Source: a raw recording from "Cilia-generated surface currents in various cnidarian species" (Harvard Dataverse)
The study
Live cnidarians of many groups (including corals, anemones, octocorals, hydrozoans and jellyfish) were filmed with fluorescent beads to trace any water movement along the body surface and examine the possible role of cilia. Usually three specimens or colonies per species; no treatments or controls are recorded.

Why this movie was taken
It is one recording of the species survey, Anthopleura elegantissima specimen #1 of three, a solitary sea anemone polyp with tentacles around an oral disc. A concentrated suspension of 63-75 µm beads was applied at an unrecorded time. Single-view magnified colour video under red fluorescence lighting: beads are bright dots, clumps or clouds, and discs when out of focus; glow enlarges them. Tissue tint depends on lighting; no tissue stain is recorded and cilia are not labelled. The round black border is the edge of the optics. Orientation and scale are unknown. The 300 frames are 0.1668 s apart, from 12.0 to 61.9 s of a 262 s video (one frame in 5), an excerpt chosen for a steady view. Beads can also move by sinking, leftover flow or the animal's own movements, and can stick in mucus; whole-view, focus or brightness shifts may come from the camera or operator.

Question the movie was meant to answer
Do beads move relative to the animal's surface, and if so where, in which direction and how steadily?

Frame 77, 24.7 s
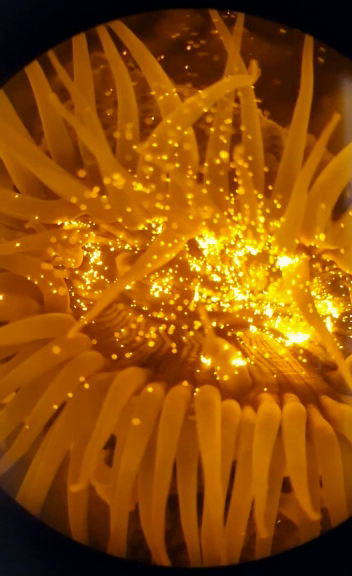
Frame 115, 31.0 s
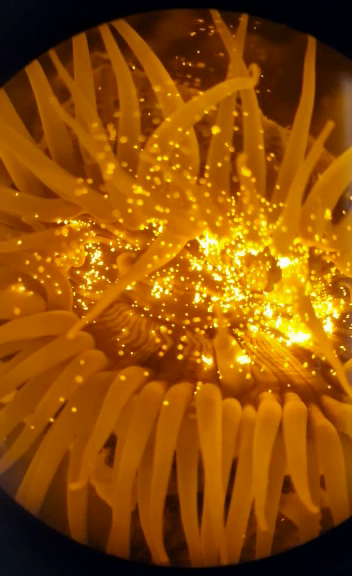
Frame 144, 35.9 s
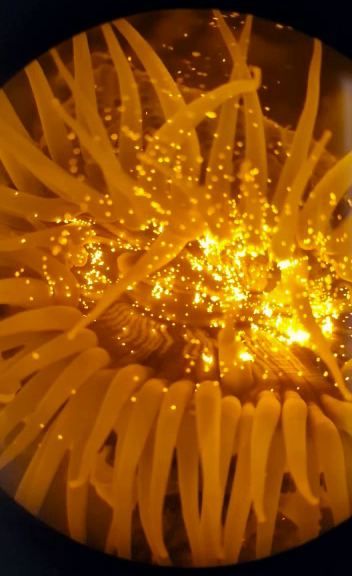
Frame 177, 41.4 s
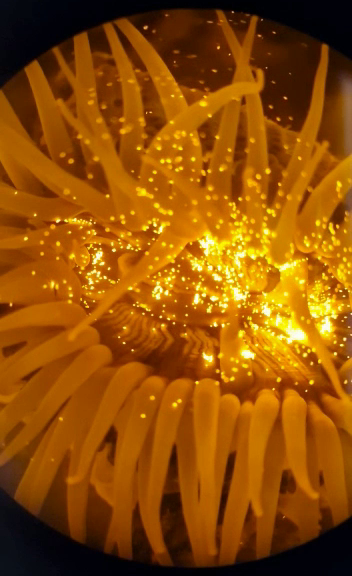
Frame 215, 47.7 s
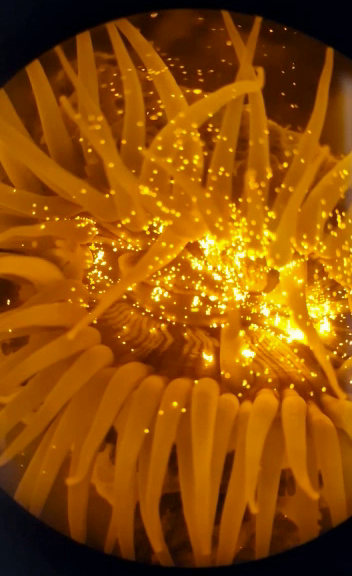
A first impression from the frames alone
A rounded, bead-free patch appears inside the supposedly anchored bead mass and stays open. Seen in frames: at 12 s this part of the disc is covered by bright beads. From about 21-25 s a small dark, rounded area shows among them. By 31-39 s it is a distinct tissue-coloured patch that persists to the end, with bright clumps around it. The notes say the main clumps stay anchored and do not mention it. Established knowledge: an anemone can open, close and evert its mouth and lips, and ciliated siphonoglyphs drive water at the mouth. Inference: this could be a mouth or lip emerging under the load, a tentacle tip pushing through it, or local removal of beads. If it is the mouth, it would place the mouth relative to the stream and mean that the animal was acting locally while the crown looked unresponsive. The mouth could not be identified, so this stays open.

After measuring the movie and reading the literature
Bare patch was always there behind drifting beads
The dark rounded spot that seemed to open in the pile of beads on this sea anemone is already visible in the first frame and in all 300 frames, and beads drifting past only partly covered it for a while.

The first reader saw a dark rounded patch come out of the bead mass on this anemone at about 21-25 s and remain, and wondered whether the animal had opened its mouth, pushed out a lip or cleared beads. At native pixel scale the patch is real, but it does not open during the excerpt.

What is not settled comes first. The anatomy of the lobe is undecided, and it dims (202 to 168) more than nearby tissue, so I cannot show that fading bead glow is the whole reason its ribs become clearer. Its fine texture early correlates only 0.52-0.65 with its late form. A slight change in tilt is possible.

The patch has three parts: a blunt, ribbed lobe, a dark recess curving round its right side, and a shadow beneath. All are visible in frame 1, at 12 s. In raw single frames the recess is darker than both neighbours in 51 of 51 frames before the claimed start and in 300 of 300 overall; when I digitally filled it, the test flagged 0 of 51. The contrast test alone is not specific, since 11% of random sites pass, but the shape and position match throughout. The raw gap is 14.5 px wide at first, 16 px in frames 21-51, and 12 px at the end. Projections that remove passing beads agree, and averaging did not create the result.

What does change is material in front. Out-of-focus beads drift over the patch at about frames 44-100, reduce the recess's dark area from 290 to 204 px, then leave; it returns to 292 px. In small thumbnails this could look like a hole appearing; that explanation of the reading is inference. The lobe is not bead-free: 5 of its 7 late spots are already there early, so local clearing is not supported.

A tentacle tip does move in just above the patch from about frame 116, covering a bright clump (251 to 122). It is separate and too late to be the patch, and shows that real changes are detected.

No comparable opening was found in 2 of 2 other movies. Specimen 3 has an unambiguous oval mouth that does not change appreciably; specimen 2 has tentacles standing among beads from the start.

The probable source paper, PMC13111671, cites this dataset. The passages retrieved describe currents and no such event; figures and supplements could not be checked. Searches found nothing matching.

Conclusion: the first reader's own refuting condition is met. The patch was already open at 12 s. Interest is low.

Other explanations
1. Mouth opens or lip everts at 21-31 s: for, the lobe is ribbed and near one end of an oval outline visible late, and it changes brightness and texture; against, recess already open in 51 of 51 earlier frames, edges move no more than about 3 px and the gap ends narrower, 12 versus 14.5 px. Probability 0.02. 2. Tentacle tip moving into view: one does enter just above right from about frame 116, hiding the upper recess and a bright clump, but it is separate and later; as cause of the patch 0.01. 3. Local ciliary or mucus clearing of anchored beads: against, 5 of 7 late lobe spots are already in place early and the recess area does not grow; 2 of 7 unmatched, so single-bead changes are possible; 0.01. 4. Camera drift, focus or exposure: drift under 2 px, lower tentacle tissue 84 to 87; minor contribution at most. Lobe identity (lip or peristome fold roughly 0.6, tentacle base or disc fold 0.4) is a judgement by eye.

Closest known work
PMC13111671 (opened): the nearest paper opened; same beads, dataset and method, reports surface currents, not a patch or mouth event. Nothing is left as new, because the event did not occur. PMC8419960 (not opened, abstract): siphonoglyph symmetry in the anemone D. lineata; relevant only to the rejected mouth idea. Searches on Anthopleura feeding and on anemone mouth and particle capture returned no matching report.

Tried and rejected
Low-percentile projections suppress passing beads and could have made a recess look open too early, so the claim was retested on raw single frames: same answer. Registration (under 2 px) does not explain the patch. Raw lobe brightness alone would mislead (202 to 168). Scattered light as the full cause of the lobe dimming could not be shown: neighbours dim less. High-pass correlation is only moderate early. The random-position control passed at 11% of sites, so the contrast test alone is not specific. Naming the lobe as mouth or tentacle was attempted and is undecided.

